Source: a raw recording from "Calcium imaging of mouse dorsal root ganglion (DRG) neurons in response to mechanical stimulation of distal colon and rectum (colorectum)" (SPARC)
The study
The authors image whole DRGs ex vivo, still connected to the distal colon and rectum, to characterise how colorectal afferents respond to mechanical and chemical stimuli and in which ganglia they lie.

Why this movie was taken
It is one of many recordings across mice, ganglia and stimuli, not chosen for what it shows. L6 DRG, female mouse, 19.7 weeks, zymosan group. The stimulus, read from the file name, is mucosal shear (fluid flow along the colorectal lining; 20-30 ml/min in the study); onset times are not recorded. VGLUT2 sensory neurons express GCaMP6f (brighter when calcium rises); widefield. Only a small share of a ganglion's neurons serve the colon. Top: fluorescence as deposited, reduced in size. Bottom: same field, aligned, each spot's rise over its baseline relative to its surroundings (black none, white 4%), lightly smoothed in space and time; it hides field-wide changes, and focus shifts, movement or debris can light it up. Rings or crescents on tissue shifts are probably dust. 175 frames, one in 12 of 2100 kept, so brief events can be missed; 0 to about 35 s, timed from this mouse's other recordings. Scale unknown.

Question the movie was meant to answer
Do any neurons in this ganglion change their calcium signal during the recording, and if so which, when and for how long?

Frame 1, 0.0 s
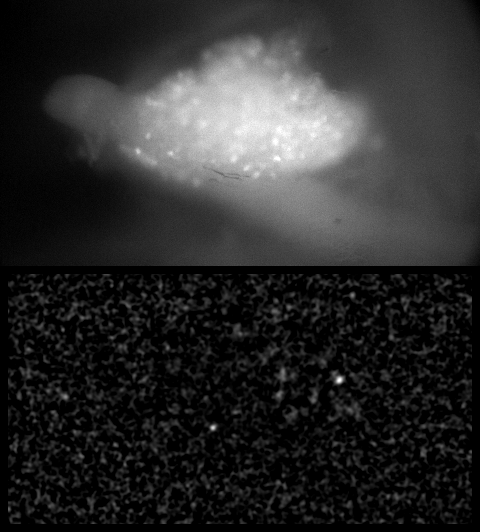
This L6 ganglion holds the cell bodies of sensory neurons whose axons run one way to the colorectum and other pelvic and hindlimb targets, and the other way to the spinal cord. The somata crowd the swollen body of the ganglion as bright round spots, while the paler tissue tapering away is probably nerve and root. Flow along the mucosa should deform endings in the colorectal lining. If that opens mechanically gated channels and triggers spikes, each spike travels to the soma and opens voltage-gated calcium channels, and GCaMP6f brightens in that cell alone. Because few neurons here serve the colon, only scattered responders are expected; zymosan, which in other work sensitises colorectal afferents, might lower their threshold.

At the start, most of the ganglion is quiet. A cell-sized spot toward the tapering end opposite the rounded stump is clearly above its baseline, and a smaller one sits at the lower margin, where nearby fibre-like debris makes it less certain. Both are probably neurons with raised calcium, but one frame cannot show whether they are firing spontaneously, responding to flow or recovering. Steady brightness in other somata reflects indicator level, resting calcium or autofluorescence, not necessarily activity.

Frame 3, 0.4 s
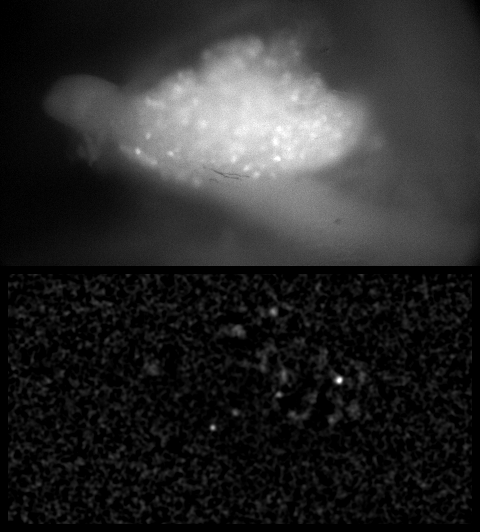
The neuron toward the tapering end keeps its calcium raised across all 0.4 s, which makes a one-frame noise spike unlikely and fits a cell already active, or still clearing calcium, when recording began. In other work, GCaMP6f in somata usually fades over several hundred milliseconds or longer after a burst, so such persistence does not require continued firing. The smaller spot at the lower margin stays in place but weakens steadily, as expected if a neuron is pumping calcium back out, although shifting debris nearby could contribute.

Two fainter cell-sized spots, one in the upper lobe and one near the lower margin, stand out more clearly now. Background noise falls over the same interval, so they may simply be easier to see; I would not call them new responses yet. The broader hazy patches are more likely out-of-focus cells or slight tissue movement than single neurons. Nothing suggests a coordinated response to flow.

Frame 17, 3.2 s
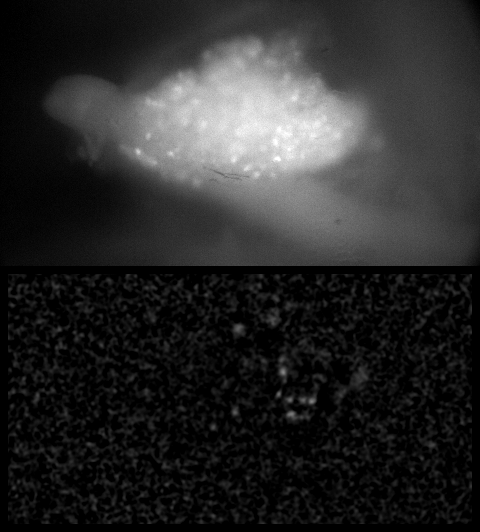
The neuron toward the tapering end is clearing its calcium. Its signal holds to about 0.8 s, falls to roughly half by 1.2 s and reaches baseline only near 2.8 s. That pace fits a burst that ended, because GCaMP6f in DRG somata usually recovers within 1-2 s of spiking (PMC6513768); with its start unseen, I cannot tie it to flow. The small cell at the lower margin fades more slowly and still keeps about a third of its opening signal at 3.2 s. A stump-end soma rises weakly around 1.4 s and is back near baseline by about 2.4 s.

Two somata in a row nearer the tapering end now gain calcium on separate courses. One jumps to about 4% above baseline near 2.4 s, dips by 3.0 s and is climbing again at 3.2 s; its neighbour starts rising around 1.6 s and holds. A fainter patch lies just below. The ganglion keeps its position and sharpness meanwhile, so two neurons firing is likelier than a tissue shift. The compact upper-lobe spot broadens and brightens briefly near 2.4 s, perhaps an out-of-focus neuron. No clear flow response has emerged.

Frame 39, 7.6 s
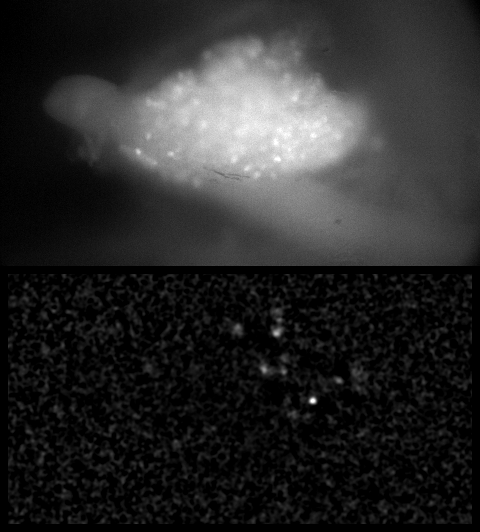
One neuron in the row nearer the tapering end fires in repeated bouts. Its calcium peaks at about 3.6, 4.8, 6.4 and 7.4 s, each time roughly 6% above baseline, and falls back part of the way between them. Spikes probably reload the soma before pumps have finished clearing the previous load, so the signal never returns to baseline. Its rise is therefore a series of steps, not one slow climb. Its neighbour behaves differently: it strengthens to a single broad peak near 5.2 s, then fades to near baseline by 7.6 s, as expected of a cell that fired for a while and stopped. The patch below them fades too.

In the upper lobe, a compact soma starts gaining calcium at about 6.2 s, reaches some 4% above baseline by 6.8 s and holds there.

These cells change independently while the ganglion only creeps, by a small fraction of a soma's width, so movement explains them poorly. There is no sign yet that the stimulus has begun; firing here is probably spontaneous.

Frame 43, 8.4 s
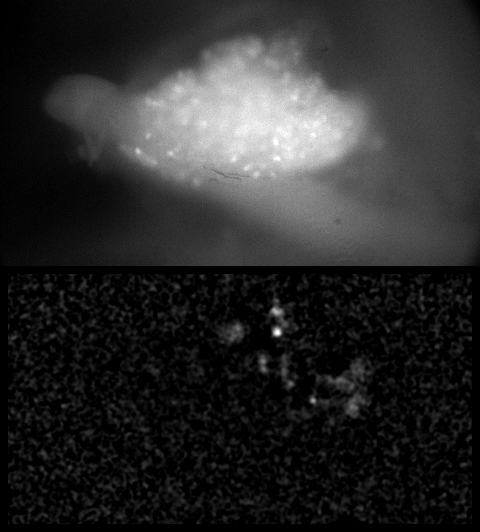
Flow probably reaches the colorectal lining here. At about 8.1 s the whole ganglion jolts by a small fraction of a soma's width within one or two frames, and its fluorescence then rises by about 1%, more in the upper lobe and at the tapering end. Other recordings of this ganglion show similar shifts and brightening as repeated plateaus during colorectal distension, so the pair probably marks a stimulus pulling on the gut. The brightening and the haze that spreads at the tapering end could be summed calcium from many out-of-focus neurons, displaced tissue, or both.

The upper-lobe neuron reacts most clearly. Already weakly raised, it slips slightly until 8.1 s, then climbs steeply to near the display ceiling at 8.4 s, a rise that fits a burst opening voltage-gated calcium channels. Other somata keep their contrast through the jolt, which makes movement a weak explanation. The patch just above it brightens at the same time.

The row neuron loses a little under half its displayed signal between 7.6 and 8.4 s, mostly before the jolt, as one of its bouts ends.

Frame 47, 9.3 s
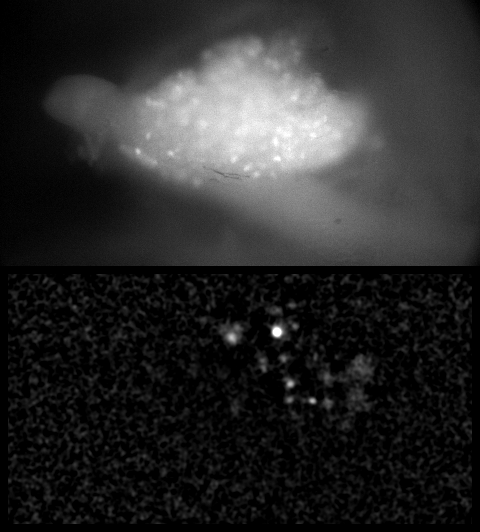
The upper-lobe neuron fires strongly just after the probable start of flow. Its signal passes the display ceiling by about 8.6 s, and the raw fluorescence keeps rising to about 12-13% above the cell's own baseline by 9.3 s. Spikes are probably arriving faster than pumps can clear the calcium.

Two more cells join it. A soma between the upper lobe and the row of bright somata was silent until 8.2 s; it appears by 8.4 s and reaches about 4% above baseline by 9.3 s. Within the hazy patch across the upper lobe, a cell-sized spot emerges and peaks near 9.3 s. Three rises within about half a second of the jolt look like joint recruitment, as expected if flow deformed several mucosal endings at once. More than a hundred other somata keep their contrast, so a change of focus explains this poorly, although for the spot inside the haze it remains possible.

The patch above the upper-lobe neuron fades, and the row neuron begins to brighten again by 9.3 s.

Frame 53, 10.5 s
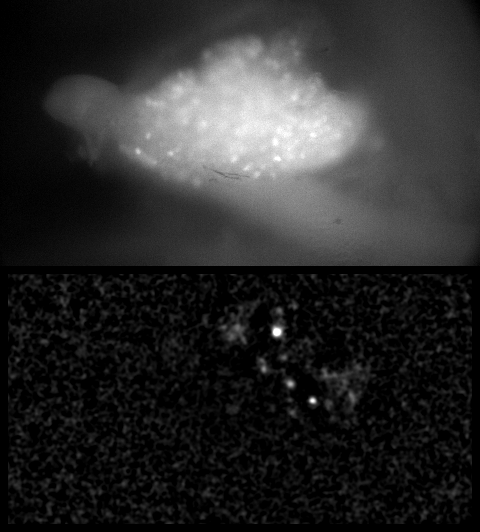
The upper-lobe neuron reaches its peak and starts to adapt. Its displayed signal stays at the ceiling, but the raw fluorescence tops out near 13% above baseline at about 9.7 s and is down to roughly 11% by 10.5 s. GCaMP6f in DRG somata usually recovers within 1-2 s once spiking stops (PMC6513768), so a fall this gentle suggests the cell is still firing, at a lower rate.

The cells that rose with it now part ways. The soma between the upper lobe and the bright row holds its signal, while the spot within the upper-lobe haze loses half of its own by 10.5 s. Different adaptation rates among flow-sensitive endings could produce this; for the hazier spot, tissue drift could too.

The row neuron that fired in bouts before the jolt fires again, in the same soma: it peaks near 9.9 s and slips slightly by 10.5 s. Because it was already active, this bout need not be a response to flow.

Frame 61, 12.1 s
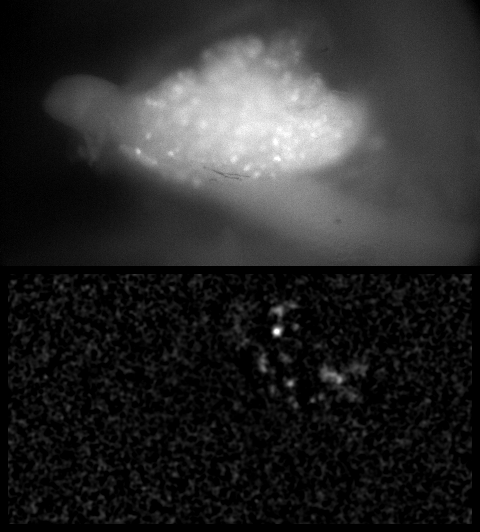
The upper-lobe neuron is adapting, although the display ceiling hides it: its raw signal slides from about 11% to 8% above baseline between 10.5 and 12.1 s, while the spot stays compact and in place. A decline this much slower than GCaMP6f's own recovery suggests continued spiking at a falling rate. The soma that rose with it, between the lobe and the bright row, eases only slightly.

The row neuron ends another bout. It fades steadily from 10.5 s to about half its raw level by 12.1 s, consistent with pumps clearing calcium after spikes stop.

Two other cells begin to gain calcium. A soma near the ganglion's centre lifts off baseline from about 10.9 s. At the tapering end, the soma that was active when the recording began brightens again from about 11.5 s inside an irregular patch wider than one cell; the patch may be out-of-focus neighbours or drift, but a core at that soma's position points to renewed firing. These staggered courses contrast with the joint rises near 8.4 s.

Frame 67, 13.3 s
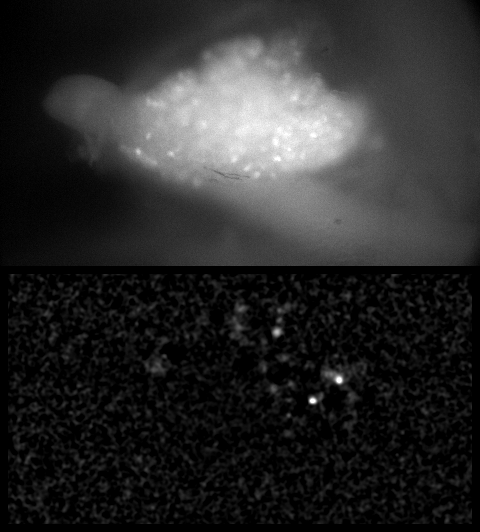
Two neurons at the tapering side fire again. The row neuron climbs from its low point at about 12.1 s to the display ceiling by 12.7 s and stays there, in the same soma that produced the earlier bouts. A rise this fast and compact fits a burst opening voltage-gated calcium channels.

Closer to the tip, the soma that was bright when the recording began returns to the same level, about 7% above baseline, by 13.3 s. It climbs over about 1.5 s, which suggests a lengthening train of spikes rather than one burst. Haze surrounds it, but the core sits where it sat at 0 s and other somata keep their contrast, so one neuron firing twice is likelier than tissue moving into focus.

The upper-lobe neuron keeps adapting, down to about 5% above baseline, and the soma that rose with it near 8.4 s falls too. Neither has recovered. The central soma strengthens gradually to around 3%. Each cell follows its own course, so these later rises need not share a trigger with the first.

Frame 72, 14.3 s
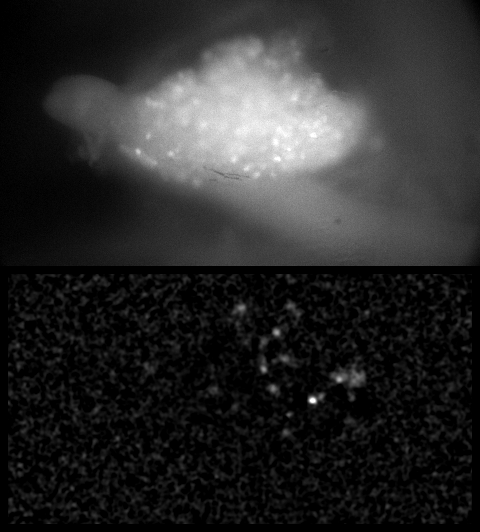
The row neuron keeps its calcium high, dipping slightly around 13.7-13.9 s and returning to the display ceiling by 14.3 s. Having lasted over 1.5 s in one compact soma, the signal probably reflects repeated spiking.

The neuron closer to the tip holds until about 13.5 s, then loses about half its raw signal by 14.3 s without reaching baseline. That rate fits spiking that stopped or slowed while pumps cleared the load. Haze spreads around it toward the tip, which a single clearing soma cannot explain; out-of-focus neighbours or slight drift could add it, but the core stays where it was.

The upper-lobe neuron continues its slow decline, still about 4% above baseline, and the soma that rose with it near 8.4 s is almost back to rest. The central soma holds near 3%, and a few weak spots between it and the upper lobe strengthen by about 13.9 s. Weak firing in several cells is possible, but these are too faint to call responders, and a faint patch near the stump fades at the same time.

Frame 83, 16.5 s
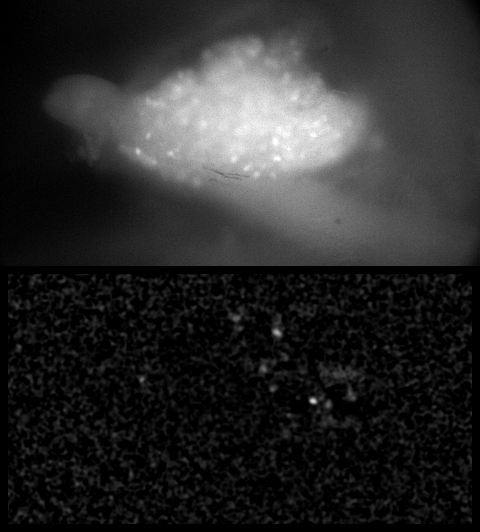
The row neuron still holds its calcium high, now almost 4 s after its rise. It dips slightly around 15.1-15.3 s, recovers by 15.7 s and starts to fall by 16.5 s. GCaMP6f in DRG somata usually recovers within 1-2 s of spiking (PMC6513768), so so long a plateau needs continued spikes; the fall suggests that firing is slowing.

The neuron closer to the tip rises a second time, peaking near 14.9 s at about 5% above baseline, then clears over the next 1.5 s. The same soma brightened at 13.3 s, so a shorter second burst is the simplest reading, with the haze around it thinning as it fades.

The upper-lobe neuron weakens until about 15.7 s and then partly recovers by 16.5 s, as renewed light firing would do. At the stump end, a small soma flickers weakly above baseline around 14.5 s and again by 16.5 s, its first clear signs of activity since about 1.4 s. Two small spots near the lower margin come and go together and remain uncertain.

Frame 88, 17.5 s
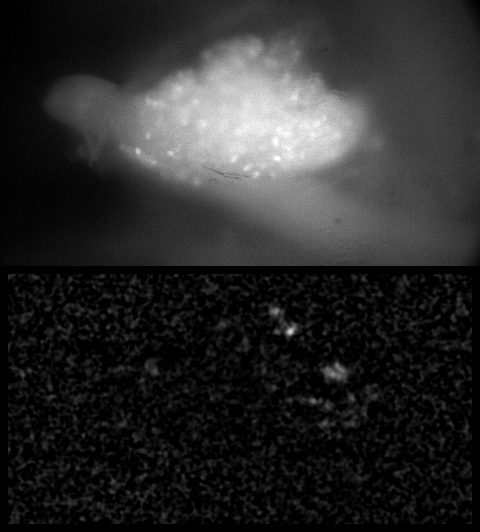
The row neuron's long plateau ends. It falls from 16.5 s to about a third of the display range by 17.3 s, at a pace that fits pumps clearing calcium once spiking stops. Other somata keep their contrast and position, so the cell has not simply left focus.

In the upper lobe, a second neuron begins to fire as the first recovers. From about 16.7 s a soma next to the established one, silent until then, climbs to nearly 5% above baseline by 17.5 s, while the established cell sinks. The two centres lie about one and a half cell widths apart and neither moves, so one spot sliding into the other is unlikely. The patch above them swells near 17.1 s and then eases.

The small stump-end soma peaks at about 16.8 s, some 4% above baseline, and falls again by 17.5 s, a weak burst of a few spikes. Between the upper lobe and the tapering end, haze condenses into a patch wider than one soma, more likely out-of-focus cells or drift than a single responder.

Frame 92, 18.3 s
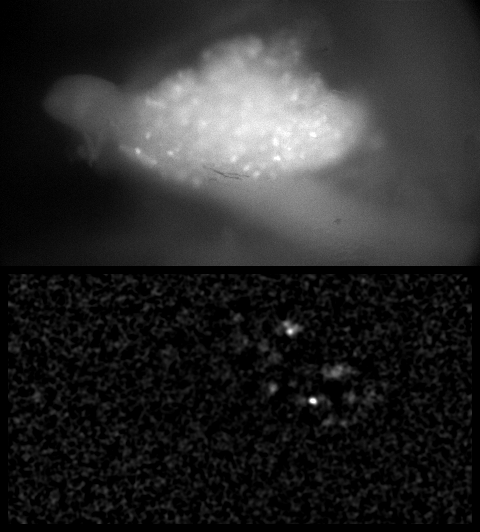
The row neuron fires yet again. From its low at about 17.3 s, its calcium signal climbs steeply by 17.9 s, reaches the display ceiling by about 18.1 s and stays there at 18.3 s. It is the same soma that held the long plateau until 16.5 s. A rise within about half a second fits a new burst reopening voltage-gated calcium channels, and other somata keep their contrast, so refocusing explains it poorly. Because this cell was firing in bouts before the ganglion jolted at 8.1 s, its rhythm is probably intrinsic or ongoing, although flow may modify it.

The newer upper-lobe neuron keeps its calcium high, at over 5% above baseline, and gains a side lobe as the patch above it disappears; some of that shape change may be drift or a neighbouring cell. The broad patch between the regions weakens and spreads. The central soma, weakly raised since about 13 s, strengthens slightly, which fits slow, low-rate firing. The stump-end soma is back to rest.

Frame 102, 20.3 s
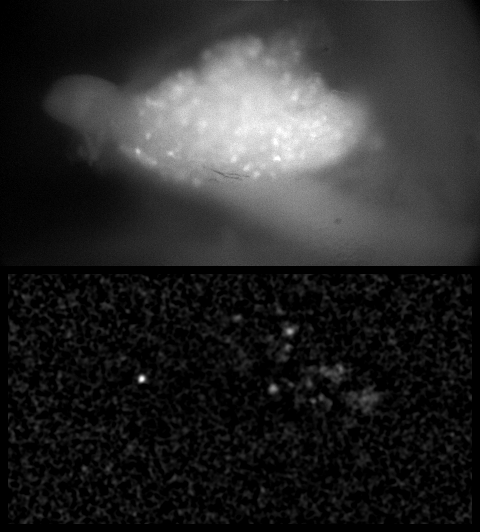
A neuron at the stump end, weakly active about two seconds earlier, now fires strongly. Its calcium signal is almost absent at 18.3 s, moderate by 18.9 s, near the display ceiling by about 19.7 s and still there at 20.3 s, close to 8% above baseline. A rise over roughly a second in one compact soma fits a train of spikes loading calcium faster than it is cleared. Its neighbours barely change, so tissue movement explains this poorly. If flow began near 8.1 s, this cell responds some ten seconds later or fires independently.

The row neuron ends its bout: it holds until about 18.7 s, falls by 19.3 s and is close to baseline by 20.5 s, consistent with calcium clearance, while other somata stay equally sharp.

The newer upper-lobe neuron eases after 19.3 s but remains raised, and the central soma persists and strengthens slightly. Haze spreads toward the tip. These staggered courses look like individual cells acting separately.

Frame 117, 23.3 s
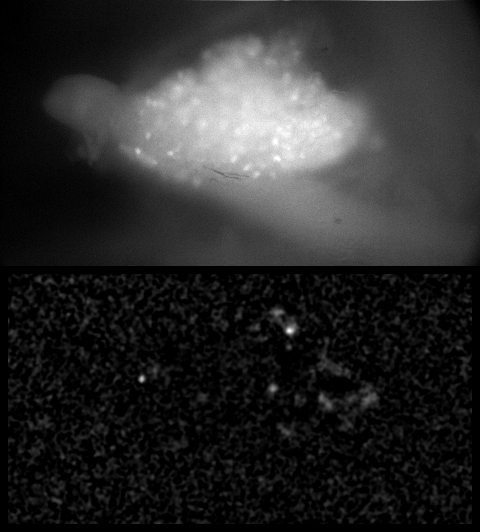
The stump-end neuron fires in two bouts. Its calcium signal falls from 20.3 s to about a third of the display range by 21.7 s, a pace that fits clearance once firing slows. It is clearly raised again by 22.3 s and stays up through 23.3 s, as expected if new spikes reopened calcium channels. The spot remains compact and in place, and nearby somata stay equally sharp across the dip, which favours activity.

The newer upper-lobe neuron strengthens by 20.9 s and holds near the display ceiling to 23.3 s, so its weakening before 20.3 s was not a final recovery. The patch above it comes and goes while the neuron stays high, with brief peaks near 20.7 and 22.7 s, pointing to separate sources more than shared movement.

The central soma weakens to about 22.3 s and recovers by 23.3 s, a small pause in otherwise weak, steady signal. Haze near the tip swells until 21.7 s, then breaks up, perhaps from drift or out-of-focus cells. The row neuron, so active earlier, stays silent. Cells here follow independent courses.

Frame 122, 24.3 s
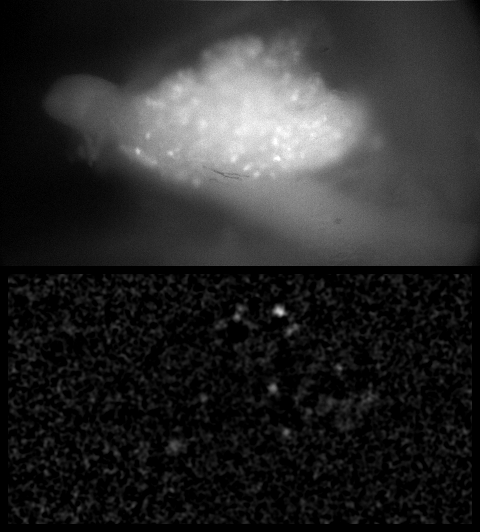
The stump-end neuron ends its second bout here. Its calcium signal, about two-thirds of the display range at 23.3 s, falls to a faint trace by 23.9-24.3 s, at a pace that fits clearance once spiking stops. A hazy patch beside it swells around 23.5 s and vanishes by about 23.9 s, perhaps an out-of-focus neighbour or a little movement.

In the upper lobe, the neuron raised since about 17 s finishes a bout of roughly seven seconds: it fades from 23.5 s to a weak remnant by 24.3 s. The patch above it tightens into a bright, cell-sized spot at the same time. These are separate places, and other somata keep their position and contrast, so one neuron recovering while another fires is more likely than a tissue shift. A dark area beside them only marks tissue that is relatively dimmer.

The central soma stays raised with little change, about 3% above baseline. Faint spots nearer the lower margin emerge, too weak to call responders.

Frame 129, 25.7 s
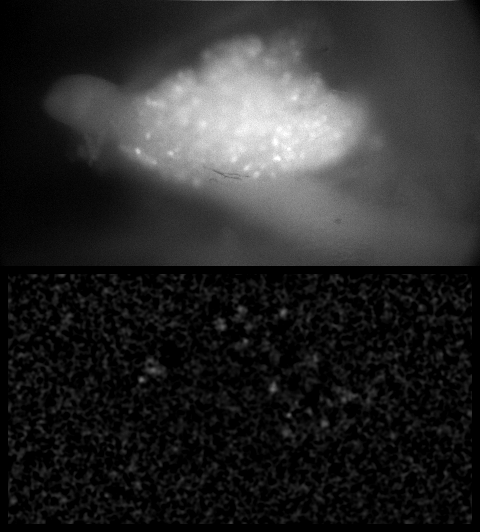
The ganglion becomes quieter here, with no neuron near the display ceiling by 25.7 s. The upper-lobe cell that had just brightened holds its calcium signal until about 24.5 s, falls to about half by 24.9-25.1 s, then fades to a weak spot. A short burst followed by pumps and mitochondria clearing calcium would give this course, although this source is broader than most and may lie out of focus. Its neighbour completes its return to baseline.

At the stump end, the neuron that has already fired twice strongly fires again, more weakly: in the same place its signal rises by 24.9 s to between 4 and 5% above baseline and weakens after 25.3 s. A hazy patch swells beside it by 25.7 s, as one did around 23.5 s, so a neighbour or slight movement may add to the picture, but the compact core does not move.

The central soma stays raised, easing only at the end, which makes weak sustained firing there credible. A small soma between the upper lobe and the tapering end lifts slightly from about 25 s. Nothing indicates new joint recruitment.

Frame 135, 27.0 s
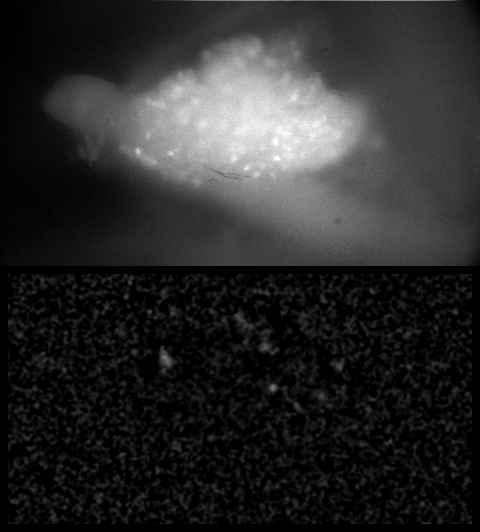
The stump end changes most, but partly through tissue movement. The repeatedly active soma and the hazy patch beside it fade together after 25.7 s. An elongated spot then appears just deeper into the ganglion by 26.4 s, strengthens to about 26.6-26.8 s and is easing by 27.0 s, about 2% above baseline and well below the display ceiling. One neuron firing a short train could load calcium at this pace. However, a dark area opens where the old patch lay as the spot rises beside it, a pairing that a small local displacement would also produce, so I would not count it as a response.

The central soma is more convincing: its signal dips slightly around 26.1 s, then stays compact and in place to 27.0 s while its surroundings rearrange. Weak, continued spiking would maintain this, and its easing at 25.7 s was not a recovery.

The upper-lobe cells have recovered, and a diffuse patch forms toward the centre, perhaps drift. The row neuron remains silent.

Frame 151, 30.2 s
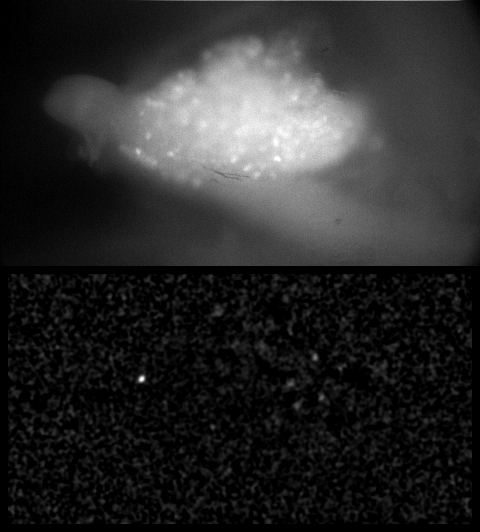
The stump-end neuron fires once more. Its calcium signal rises weakly around 27.6-28.0 s, slips until about 28.6 s, then climbs steeply to reach two-thirds of the display range by 29.2 s and near the ceiling by 30.2 s. It is the same soma as in the bouts near 17, 20, 23 and 25 s. A burst opening voltage-gated calcium channels, sustained by further spikes, would give this course. Other somata there keep their sharpness, and the elongated patch deeper in the ganglion had faded by 28.0 s, so neither refocusing nor a sliding patch accounts for it.

The central soma dips, recovers by 28.0 s, then fades to a faint trace by 29.2 s, consistent with weak firing that ended after more than 15 s. Between the upper lobe and the tapering end, a small soma brightens around 27.8 s and again near 29.6 s, each time in the same place, probably short bursts. A diffuse patch above the central soma fades. One cell rises as another falls, so shared recruitment is unlikely here.

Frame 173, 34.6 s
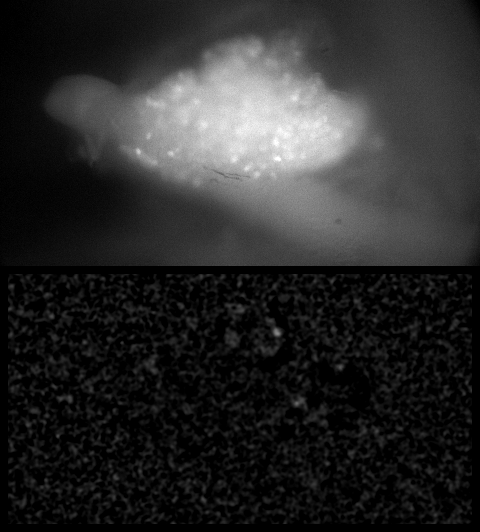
Flow probably stops early in this interval. From about 30.2 to 31.0 s the ganglion slips back toward the position it held before the 8.1 s jolt, and by 33 s its fluorescence has dimmed by about half a percent, so the stimulus probably lasted some 22 s.

The stump-end neuron outlasts this. Its calcium peaks near 30.4 s, dips around 31.2 s and peaks again at 32.0 s, each time about 8% above baseline, then falls to a faint trace by 34.4 s. The dip and second peak suggest renewed spiking, and the final decay of about 2 s fits pumps and mitochondria clearing calcium. The spot stays compact, and other somata keep their contrast, so focus does not explain the fall.

A small soma between the upper lobe and the tapering end brightens for a third time, peaks near 31.4 s at between 4 and 5% above baseline and is fading at 32.4 s, probably another short burst.

In the upper lobe, the neuron that rose at the 8.1 s jolt begins to gain calcium again from about 32.8 s and is still strengthening at 34.6 s.

